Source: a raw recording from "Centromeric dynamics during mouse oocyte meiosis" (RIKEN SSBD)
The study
A set of confocal time-lapses of mouse oocytes on SUMO, PIAS ligases (SUMO ligases), Sgo2 and PP2A at centromeres, and on centromeric cohesion.

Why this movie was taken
It is one of several recordings of oocytes expressing mEGFP-PIAS1; others in the collection express PIAS1(dn), the dominant-negative C350S form, and presumably serve as a comparison. Left panel: fluorescence, a maximum projection of 10 planes 2.7 µm apart, with mEGFP-PIAS1 in green and H2B-mCherry (chromosomes) in magenta. Depth is lost, and overlap of colours need not mean contact. Right panel: transmitted light, middle plane only. There are 105 frames about 9.46 min apart, from 0 to 983.4 min; the stage at the first frame is not recorded. Field 30 µm, 0.094 µm per pixel. No treatment time is given. Images are smoothed, gamma 0.8, with one fixed contrast per channel for this movie, so a weak channel can show mostly background and brightness cannot be compared between movies. Bleaching is uncorrected. Jumps of the whole field are probably the microscope re-centring on the chromosomes. Nobody chose this recording for what it shows.
Question the movie can be used to ask: where is mEGFP-PIAS1 relative to the chromosomes, and does this change as the oocyte is followed over time?

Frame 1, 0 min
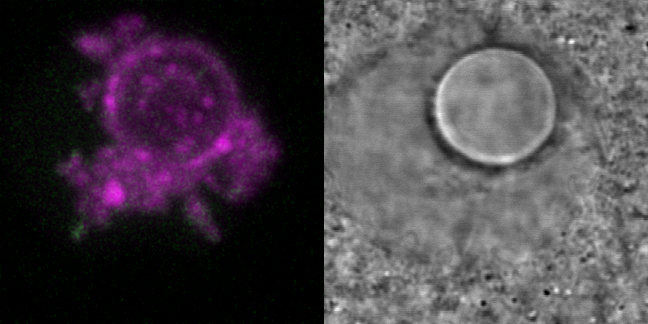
This is a fully grown mouse oocyte still arrested in prophase I, with its germinal vesicle (the large oocyte nucleus) intact. Transmitted light shows smooth nucleoplasm bounded by granular cytoplasm, and inside it a round nucleolus about 11 µm across. H2B-mCherry marks chromatin wrapped around that nucleolus as a near-complete rim, with the rest gathered in clumps and short arms beside it. This resembles the "surrounded nucleolus" state, which in other work accompanies transcriptional silencing and competence to resume meiosis. The brightest H2B spots are probably clustered pericentromeric heterochromatin; the spots across the nucleolus face may lie on its upper or lower surface, collapsed by projection.

When arrest lifts, CDK1 activation normally dissolves the envelope, the bivalents condense and a spindle aligns them. Separase then cleaves arm cohesin at anaphase I, while Sgo2–PP2A protects centromeric cohesin until meiosis II. PIAS1 attaches SUMO to target proteins, so the recording asks where this ligase sits as chromosomes pass through these steps.

At present mEGFP-PIAS1 is dim but clearly nuclear. It is spread over the chromatin clumps and the perinucleolar rim, two to three times brighter there than in the surrounding nucleoplasm, and close to absent from the cytoplasm. A few tips of the chromatin arms are brightest. This broad chromatin association fits an imported nuclear ligase; it shows no discrete centromeric pattern.

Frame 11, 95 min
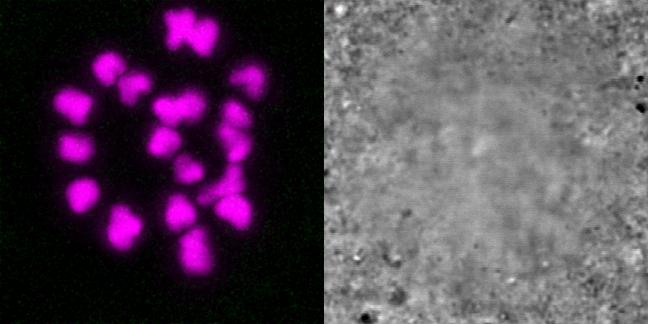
The oocyte has resumed meiosis and is now in early prometaphase I. Between 28 and 38 min the germinal vesicle broke down: at 28 min the nucleolus was still round though the nuclear outline was already less distinct, and by 38 min nucleolus and outline had both gone. H2B-mCherry chromatin then compacted into thick, bright, tangled masses by 47 min. This abrupt switch fits CDK1 activation, which drives lamina disassembly, nucleolar dissolution and condensin-dependent compaction.

mEGFP-PIAS1 leaves the chromatin during the same step. Its chromatin signal is steady through 19 min, falls to roughly a third by 28 min, before the nucleolus dissolves, and is undetectable at 38 min. Early leakage through a permeabilising envelope, diluting a small nuclear pool into a large cytoplasm, would give this order; release from chromatin as CDK1 rises may add to it. So weak a signal cannot exclude traces of PIAS1 at centromeres.

Chromosomes separated from the tangle by 66–76 min and spread apart. Most now stand as short, lobed bodies, roughly in number with the 20 bivalents expected, several surrounding a chromosome-poor area. In other mouse oocytes, chromosomes move over the surface of a spherical spindle before forming a belt (PMC12457643); that probably explains the spreading, though tubulin is unlabelled.

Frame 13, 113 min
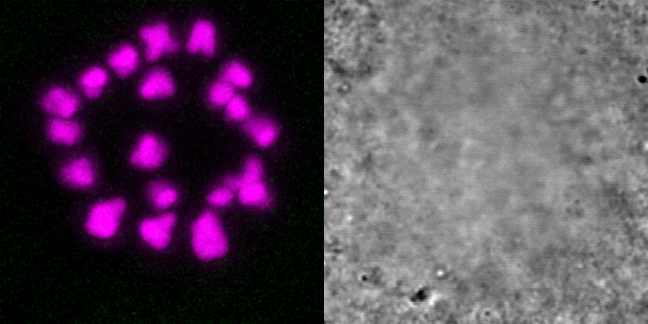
The bivalents are moving outward into a ring, in late-early prometaphase I, with no sign yet of alignment on a plate. At 95 min several sat inside an elongated outline. The joined central pair had separated by 104 min, and by 113 min only about three bodies remain inside a rounder ring roughly 22 µm across. This probably represents the prometaphase belt known from other mouse oocytes, in which chromosomes gather around the equator of the forming spindle, seen here nearly along its axis. A shell of bivalents over a microtubule ball could look similar in projection, although it should leave more of them in the middle. The granule-poor cytoplasm in and around the ring fits a spindle excluding organelles, but tubulin is unlabelled.

The bivalents stay compact, with several showing lobes or tapered tips, and I see no separation of homologues. mEGFP-PIAS1 remains at background on chromosomes and between them, so no centromeric enrichment is detectable at this stage.

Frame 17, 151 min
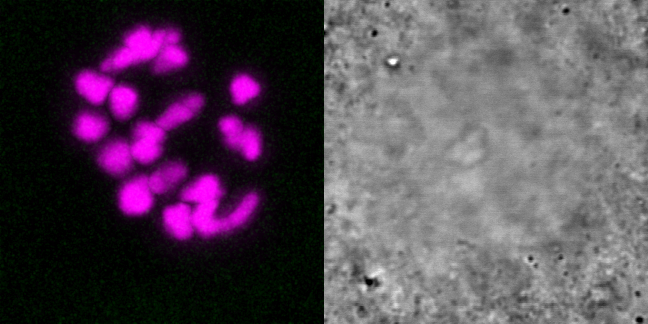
The bivalents are leaving the open ring and becoming more crowded, while some are drawn out into rods, which suggests that the spindle is reorganising and beginning to pull on them. The ring first flattened to about 25 by 20 µm at 123–132 min, then drew in, reaching about 17 by 20 µm by 151 min with bivalents now crossing its interior. A tilting belt could produce the narrowing in projection, but tilt alone would not easily explain the change in shape. From 142 min one bivalent is a long, curved rod, and by 151 min another near the centre is also extended, lying roughly parallel to it.

Probably microtubules from opposite sides are stretching them as the spindle becomes bipolar; in other mouse oocytes this precedes stable, end-on kinetochore attachment. Rotation of a bivalent into the image plane could also lengthen it. No plate has formed, and I see no homologues separating. mEGFP-PIAS1 remains at background, so this reorganisation brings no detectable chromosomal recruitment.

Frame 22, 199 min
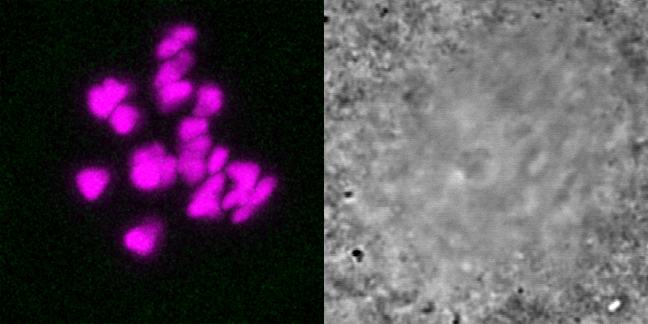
The oocyte is in mid-prometaphase I, with bivalents coming under tension along a shared axis but not yet gathering on an equator. Up to 180 min several bivalents became rods or tapered bodies lying roughly parallel. This supports the earlier inference of pulling from opposite sides, because random rotation would not give so many the same direction. Between 180 and 199 min the arrangement changed faster: many bivalents now form a loose, irregular band about 18 µm long, their long axes mostly crossing it obliquely. The whole set is no more compact than before, about 22 by 17 µm compared with 22 by 14 µm at 161 min, so the band is not evidence of congression.

Four or so compact bivalents remain well to one side, some about 10 µm away. They probably lack stable bi-oriented attachments and may lie nearer one pole, but a tilted belt collapsed by projection could also place them there. Prolonged attachment correction is normal in mouse oocytes, so this is not evidence of a defect. I see no homologue separation. Diffuse cytoplasmic signal has crept up since about 100 min, perhaps newly made mEGFP-PIAS1, but none is detectably enriched on the chromosomes, including at the tips of stretched bivalents.

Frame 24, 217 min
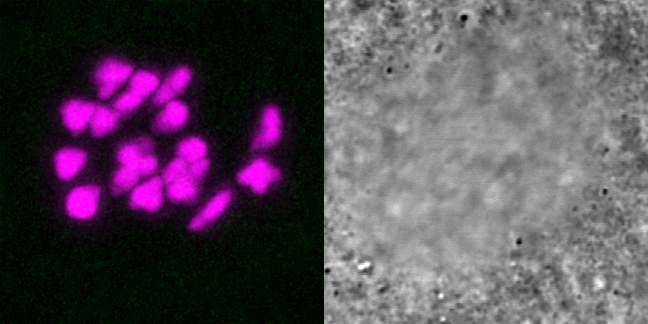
The bivalents remain in mid-prometaphase I and have not held an equatorial arrangement. The loose band of 199 min had broken into separate groups by 208 min, so it was a transient grouping or a view created by projection. By 217 min three bivalents lie across a clear gap from the rest, with other compact ones still at the opposite edge.

The pulling axis looks more stable than the positions: rods in both the upper group and the outlying set still point roughly the same way. This suggests that a bipolar spindle is present, but that attachments are still being made and corrected. Spindle rotation or tilt probably contributes too, and I cannot separate it from individual movements.

One outlying bivalent now shows four lobes, as expected for homologues still linked by a chiasma. I see no homologue separation, and mEGFP-PIAS1 shows no enrichment on the chromosomes.

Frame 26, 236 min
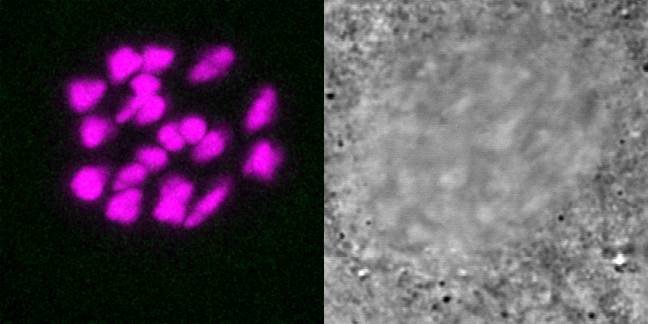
The bivalents are still unaligned in mid-prometaphase I, with those in the interior moving individually while several at the rim hold their places. Between 217 and 236 min the crowded inner groups open out, passing through a short-lived oblique chain at 227 min, until most bivalents can be told apart. Meanwhile the round bivalent at one edge, the slender rod and the outlying pair keep nearly the same spacing. Rigid rotation or tilt of the whole spindle would not easily produce that mixture, so at least some of the rearrangement is probably individual movement, as kinetochore attachments and microtubule pushing are renegotiated.

Several rods keep a shared orientation, which still favours a bipolar pulling axis, but the set spans about 20 by 17 µm without a plate. Roughly 19–20 bodies can be counted, as expected if homologues remain joined by chiasmata and arm cohesion. mEGFP-PIAS1 stays at background, even on these better-separated bivalents, so it shows no detectable centromeric or arm enrichment.

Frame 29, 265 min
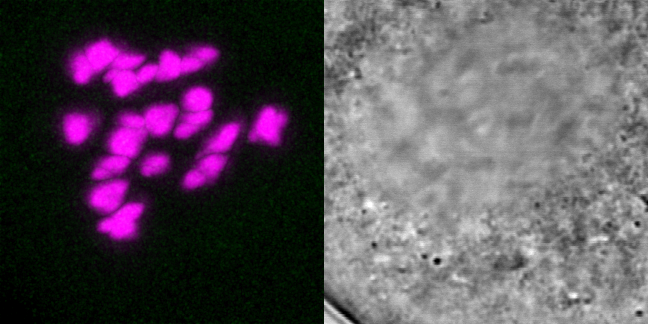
The bivalents remain in prometaphase I, still trading neighbours rather than converging on an equator. Between 236 and 255 min the upper group crowds together and a chromosome-poor gap opens below it; by 265 min that group has become an overlapping row about 13 µm long. Inner rods briefly stack side by side at 255 min, then partly disperse, and the four-lobed outlying bivalent loses the rod that had been beside it.

The many rods that share an oblique axis keep favouring bipolar pulling. Neither the row nor the chain below it lies across that axis as a plate should, so attachments are probably still being corrected, with spindle tilt perhaps contributing. The gap is not anaphase: the groups are uneven, and the bodies keep bivalent size and lobing.

The oocyte edge has entered the field, so the chromosomes may be slightly nearer the cortex, but re-centring and oocyte rotation make migration uncertain. The edge also shows that the cytoplasm is now brighter than the medium in the mEGFP-PIAS1 channel, after a slow, steady rise since about 100 min; this is probably newly made fusion protein accumulating. The chromosomes still gain no clear enrichment over it.

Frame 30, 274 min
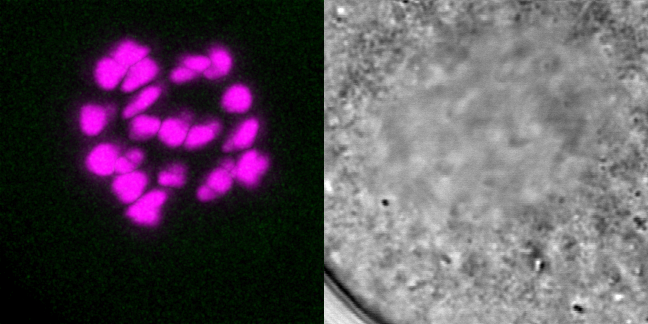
The bivalents are still exchanging neighbours in prometaphase I, and the interval brings a reshuffle rather than congression. The overlapping row of 265 min has split into two clusters, confirming that it was not a forming plate. Three inner bivalents now form a short chain across the middle, and the round bivalent has left its partner for the rim. The four-lobed outlier has come in beside a rod, moving roughly 5 µm relative to the lower bivalents, which largely keep their arrangement. The whole set is rounder and tighter, about 17 µm across. Such uneven displacements fit continuing capture and release of kinetochore attachments, although a tilting spindle could contribute in projection.

Several rods keep their oblique orientation, so bipolar pulling probably persists. About 19 bodies remain, with no homologue separation. The oocyte edge and chromosomes shifted together, giving no support for migration toward the cortex. mEGFP-PIAS1 stays at background.

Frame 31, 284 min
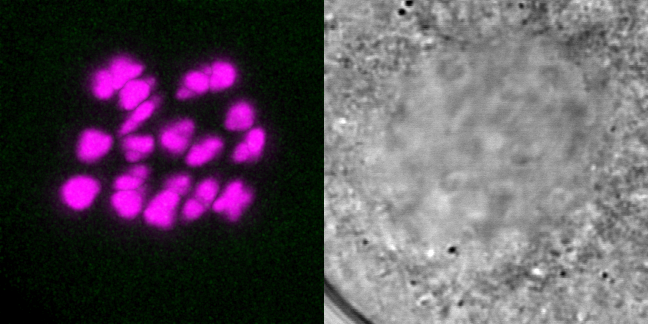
The bivalents remain unaligned in prometaphase I, and this interval's movement is mostly in the lower half of the set. Relative to the upper clusters and the slender rod, which nearly keep their spacing, the round lower bivalent moves outward by about 3 µm. Its former neighbours and those on the opposite side shift by roughly 2–3 µm into a loose row about 18 µm long. The three-member inner chain opens up. Such uneven motion is probably local attachment turnover, although tilt of one part of a belt could also line bodies up in projection.

The slender rod, several inner bivalents and a two-lobed bivalent in the new row still share the oblique axis, supporting persistent bipolar pulling. The row does not lie squarely across that axis and most bivalents are outside it, so I would not call it a plate. The two lobes remain close, giving no evidence of homologue separation. mEGFP-PIAS1 stays at background.

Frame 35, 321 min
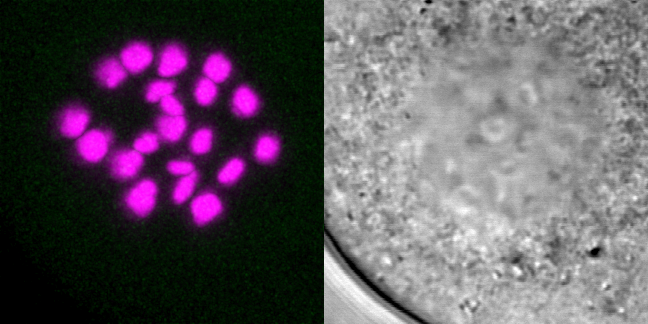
The bivalents are probably still held under bipolar pull, but the spindle axis now seems to be tilting toward the line of view. Between 284 and 303 min the lower row breaks up and bodies crowd into an inner chain. By 312 min they have begun to separate, and by 321 min most lobed rods have become compact ovals in an irregular rim around several inner bivalents, spanning about 21 by 17 µm. Bivalents stretched along an axis seen nearly end-on would look this way; relaxed tension is an alternative.

A metaphase plate viewed face-on would also be a disc of separate bodies, so in this view the lack of a bar no longer argues against a plate. Height differences are hidden, so alignment remains unproven.

I now count 20 bodies, as expected for intact bivalents. The oocyte edge has come a few micrometres closer to them, though cell rotation could explain that.

mEGFP-PIAS1 is just becoming detectable on chromosomes. At 312–321 min faint patches lie over many bivalents, roughly 40% above a cytoplasm that is itself still brightening. Slow build-up of the fusion protein could carry it past the detection limit, so the timing need not mark a switch in binding.

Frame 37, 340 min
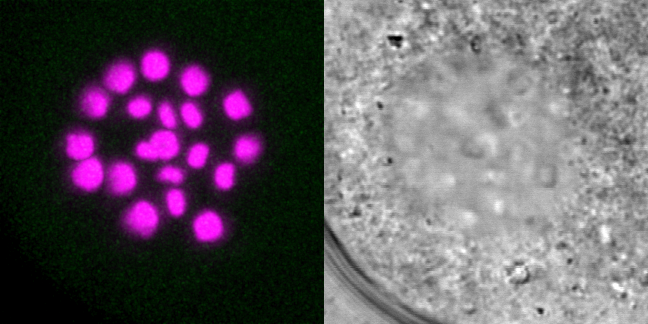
The bivalents are settling into a round rosette, probably a metaphase I-like equatorial arrangement seen nearly along the spindle axis. All 20 can be followed from 321 to 340 min, and nearly all keep their places in the rim or interior, a contrast with the earlier neighbour exchange. The set rounds from about 21 by 17 µm to 19 by 17 µm. Rods in the lower and side regions shorten into ovals at the same time, which supports the spindle axis turning toward the line of view; lower tension could also shorten them, but would not by itself explain the tidy rosette.

The larger bodies form the rim and the smaller ones sit inside. In other cells, prometaphase and metaphase rosettes often sort chromosomes by size this way, although bivalent shape and tilt also affect projected size. The quieter positions suggest more stable, bi-oriented attachments, but hidden height leaves plate formation unproven. Homologues remain joined.

mEGFP-PIAS1 now marks most bivalents faintly, about 50% above the cytoplasm. The patches are broad and cover the chromosome bodies rather than forming foci, so PIAS1 is at least loosely on chromatin, with no centromeric pattern resolved.

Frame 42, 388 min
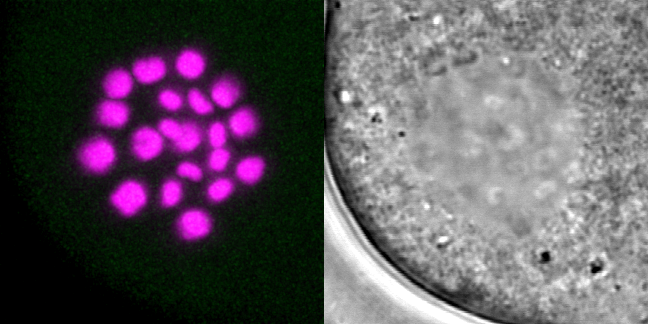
The bivalents have held the round rosette for another 48 min, which strengthens the reading of a metaphase I plate seen nearly end-on. All 20 keep their neighbours apart from small shifts, with larger ones mostly on the rim, and the set stays about 18 µm across. The rosette also turns gradually by roughly 15° about its centre. Most bivalents turn together, so the spindle or whole oocyte is probably rotating, unlike the earlier uneven exchanges. Smaller inner bivalents still adjust locally; one changes position around its larger central neighbour.

The granule-poor zone is now nearly circular, as expected for a spindle cross-section, though tubulin and height remain unseen. The cortex is perhaps 1–2 µm nearer, too little to show migration.

No homologues separate, so chiasmata and arm cohesion evidently still hold. mEGFP-PIAS1 keeps a faint, broad enrichment over nearly every bivalent, about 50–60% above the cytoplasm. Chromosome and cytoplasm signals brighten slowly together, as expected if the fusion protein is still accumulating while a modest fraction binds chromatin; no foci have formed.

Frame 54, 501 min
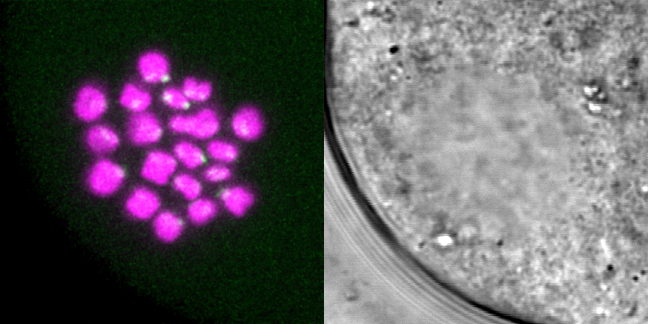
MEGFP-PIAS1 changes from a faint veil over the bivalents to discrete foci, its clearest change since meiosis resumed. The broad chromatin signal keeps strengthening slowly through 454 min. The first foci appear at 463–473 min, about a dozen are present at 482 min and over thirty by 501 min, at chromosome margins or over the H2B-mCherry. Mouse centromeres lie at chromosome ends, so these compact foci are probably centromeric or pericentromeric, although no centromere marker confirms it. Many sit on the same side of their bivalents, and several bivalents carry a pair, as expected if a slightly tilted spindle axis offsets the two poleward ends in projection.

Two processes seem to combine. Cytoplasmic signal rises steadily by about half from 388 min, consistent with continuing expression. Signal on the chromosomes above that level rises four- to fivefold, mostly after 463 min, which expression alone would not easily give. Cooperative binding, a modification of PIAS1 or its targets, or a change at centromeres could drive the faster step; the movie does not report which.

About 20 bodies still form a rosette, now about 19 by 15 µm, after further rotation and local shifts. I see no homologue separation, although a small initial separation along this near end-on axis would be hidden.

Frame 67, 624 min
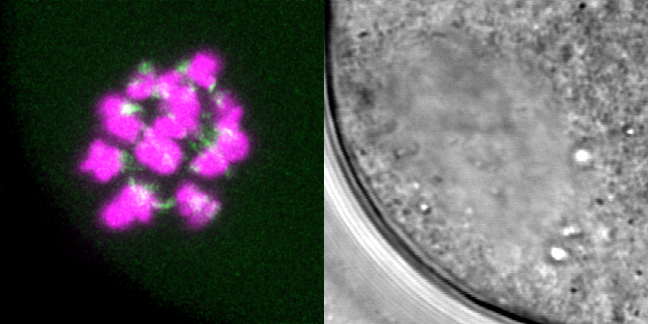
MEGFP-PIAS1 builds up strongly at the poleward ends of the bivalents while homologues stay together. Chromosomal signal rises until about 539 min and then levels off. By 520–539 min several bivalents lie lengthwise in view as the spindle axis tips toward the image plane, and many rods carry PIAS1 at both ends. That is the geometry expected of homologous centromeres pulled to opposite poles, and it shows these rods still intact.

The tilt also reveals that alignment is incomplete. At 530–548 min one bivalent stands apart, about 9 µm from the centre of a set whose other members form a band roughly 12 µm deep. It carries two PIAS1 foci, consistent with a whole bivalent, and by 558–567 min it is back among its neighbours. It may have congressed late, although returning tilt could also bring it in.

From 567 min the foci grow into streaks and tufts, some about 2 µm long, reaching beyond the main H2B-mCherry bodies. Spindle force may be stretching centromeric chromatin or kinetochore material, or PIAS1 may be spreading onto attached microtubules; without markers I cannot choose.

By 624 min bivalents overlap in an irregular group, at least partly through projection, and no two segregating sets are present. Division is probably delayed or stalled; PIAS1 overexpression or imaging stress might contribute, but that is a guess.

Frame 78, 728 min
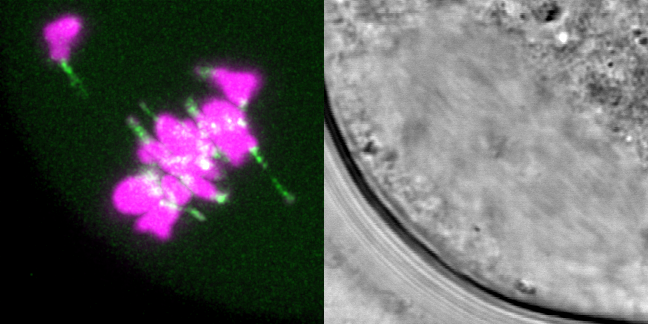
The spindle has turned side-on, and most bivalents now form a crowded equatorial plate seen edge-on. Bodies overlap in an irregular group through 671 min, then draw into a band that narrows to about 9 µm by 728 min. The band, about 17 µm long, lies across an axis also marked by fibrous texture in the granule-poor zone.

mEGFP-PIAS1 draws out along this axis on both sides of the plate, reaching about 6 µm as a beaded thread. Opposed pulling on bi-oriented bivalents would produce this, but stretched centromeric chromatin, kinetochore material and kinetochore microtubules remain possible carriers.

One chromosome body has failed to join the plate. It moves from about 9 µm from the plate's centre at 690 min to about 16 µm at 728 min, roughly 0.2 µm per minute, with spindle tilt perhaps adding to the apparent movement. Its thread trails toward the plate, perhaps tethered to microtubules or another chromosome. Its H2B-mCherry content is within the range of other single bodies, and PIAS1 also marks its side away from the plate, so it may be an intact bivalent, but a large univalent is not excluded. With no matching opposite set, this is not normal anaphase I. A misattached chromosome like this could help keep the spindle checkpoint on: in other mouse oocytes a single bivalent is enough (PMC3220673).

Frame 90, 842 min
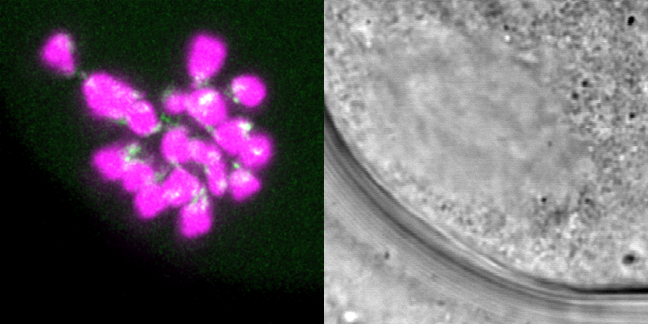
The edge-on plate has opened into a rounded set of separate bodies, probably because the spindle axis is tipping back toward the line of view while the plate itself loosens. The band is tightest at 747 min, with long mEGFP-PIAS1 threads still on both sides until 785 min, then broadens quickly to about 16–18 µm in each direction. The fibrous texture fades and the granule-poor zone rounds, supporting tilt. Yet the outlier's distance from the set's centre shrinks only modestly, from about 17 to 14 µm, so tilt alone seems too small to explain the opening, unless the outlier also moved.

The far-side thread shortens by 804 min and is lost by 823 min, leaving short tufts and foci at chromosome margins. Foreshortening, lower tension or loss of a microtubule link could each do this.

About 18–19 bodies remain, with no two segregating sets. Roughly 13 h after germinal vesicle breakdown, later than most mouse oocytes divide, this strengthens the case for a meiosis I delay or arrest.

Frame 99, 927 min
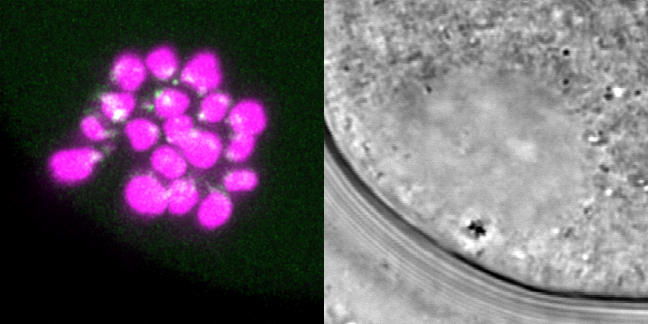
The chromosomes have settled back into a round rosette, probably because the spindle axis has tipped further toward the line of view. Most of the change comes by 870 min, when the crowded bodies open into compact, largely separate ones. From 889 to 927 min the rosette turns by roughly 45° as neighbours shift locally, faster than in the first rosette, so the spindle or oocyte is probably rotating.

The outlier comes closer to the set, from about 14 to 11 µm between 842 and 870 min, and at 879 min it overlaps a larger rim neighbour. The single body that then projects from the rim, about 10 µm from the centre, is larger than the outlier was, so it may be the two overlapping or the neighbour alone. Tilt could account for much of this approach, but late congression would look similar.

mEGFP-PIAS1 tufts on several rim chromosomes point inward, as expected if they follow pulling forces toward poles lying near the centre in this view. The threads have given way to short tufts and foci, yet chromosomal signal falls only slightly, so foreshortening or reduced stretching explains the change better than loss of PIAS1.

About 18–19 bodies remain without two segregating sets, consistent with continuing meiosis I arrest.

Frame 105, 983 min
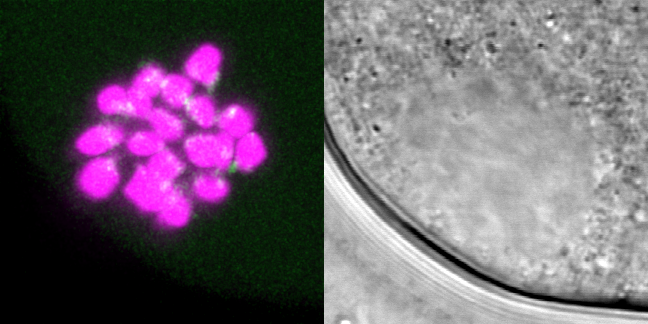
The chromosomes remain in meiosis I as the recording ends, almost 16 h after germinal vesicle breakdown, and the spindle is probably tilting again. The body projecting from the rim draws in by about 946 min and stays on the rim; I cannot say securely whether it is the former outlier. From 955 min round bodies crowd and overlap, and by 964 min several have become ovals on a shared oblique axis. Fibrous texture returns along a similar direction, as expected if the spindle and its stretched bivalents tip toward the image plane. By 983 min the bodies partly reopen.

mEGFP-PIAS1 tufts persist through 955 min, then shorten, with one inward streak on an upper rim chromosome and one bright spot at the opposite side standing out. Weaker foci remain on most chromosomes, so PIAS1 has declined rather than gone: the chromosomal signal is roughly 10% lower than at 927 min and its brightest parts about 15% lower, while the cytoplasm is almost unchanged. If the axis is tipping sideways, foreshortening explains this poorly; reduced stretching, partial release or bleaching fits better.

With roughly 18 bodies, no two segregating sets and no polar body in view, prolonged delay or arrest remains likely, its cause unknown.

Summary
In meiosis I, spindle microtubules orient bivalents while chiasmata and arm cohesion hold homologues together until separase acts; PIAS1 attaches SUMO to proteins. This oocyte began with an intact germinal vesicle, chromatin around its nucleolus and mEGFP-PIAS1 spread over that chromatin. The envelope broke down between 28 and 38 min and PIAS1 dispersed. The bivalents individualised by about 66–76 min, formed a ring by 113 min, then stretched into rods as bipolar pull developed. They traded neighbours until about 303 min, then settled by 340 min into a rosette, probably a metaphase plate seen end-on. PIAS1 returned to chromosomes faintly by 321–340 min, formed foci from 463–501 min and grew into tufts and threads by 567–785 min. One bivalent stood apart at 530–548 min. At 728 min an edge-on plate was visible with one chromosome body outside it. The set reopened, largely through spindle tilt, and the outlier drew in. At 983 min, almost 16 h after breakdown, no homologue segregation had been seen, so meiosis I was delayed or arrested.

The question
Yes, the localisation changes. mEGFP-PIAS1 is nuclear and two to three times enriched on prophase chromatin (0–19 min), falls at 28 min and is undetectable at 38 min. Diffuse cytoplasmic signal then climbs steadily from about 100 min. A broad, faint signal on bivalents emerges by 321–340 min, and foci appear at margins from 463 to 501 min, faster than the cytoplasm brightens; rods marked at both ends at 520–539 min favour centromeric ends. Signal extends beyond H2B-mCherry by 567–624 min, forms axial threads around 728–785 min, and shortens to weaker foci on most chromosomes by 983 min. Two PIAS1(dn) recordings show nuclear signal in prophase but no enrichment on equally visible chromosomes later, so the signal here is not spill-over from H2B-mCherry. Centromeric identity lacks a marker, projection hides depth, and signal early in prometaphase may fall below detection.

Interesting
1. PIAS1 threads reach about 6 µm along the spindle axis. They could be stretched centromeric chromatin, kinetochore material or PIAS1 on microtubules. A sister recording that had already divided (L12) shows a shorter one, so a thread does not require arrest in meiosis I. Label centromeric DNA, kinetochores and tubulin; cold or nocodazole treatment would test dependence on microtubules.

2. PIAS1 accumulates on chromosomes hours after breakdown, without division following. Rising expression contributes, but the step at 463–539 min outpaces it, suggesting regulated or cooperative recruitment. In sister recordings PIAS1 also accumulates late, in one after anaphase I, so recruitment is not tied to one stage, and not every expressing oocyte arrests. Compare uninjected, low-dose, PIAS1(dn) and mEGFP-only oocytes, and follow securin and cyclin B1; an MPS1 inhibitor would test whether the spindle checkpoint maintains arrest.

3. One chromosome body lies about 16 µm from the plate centre at 728 min and later approaches the set, where its identity is lost. It may be a bivalent with a lost attachment, or an early-separated univalent; its H2B content does not decide. A single bivalent can keep the checkpoint active in mouse oocytes (PMC3220673), but no division had come before it left. Three-dimensional tracking with kinetochore markers, then spreads and cohesin staining, would help decide.

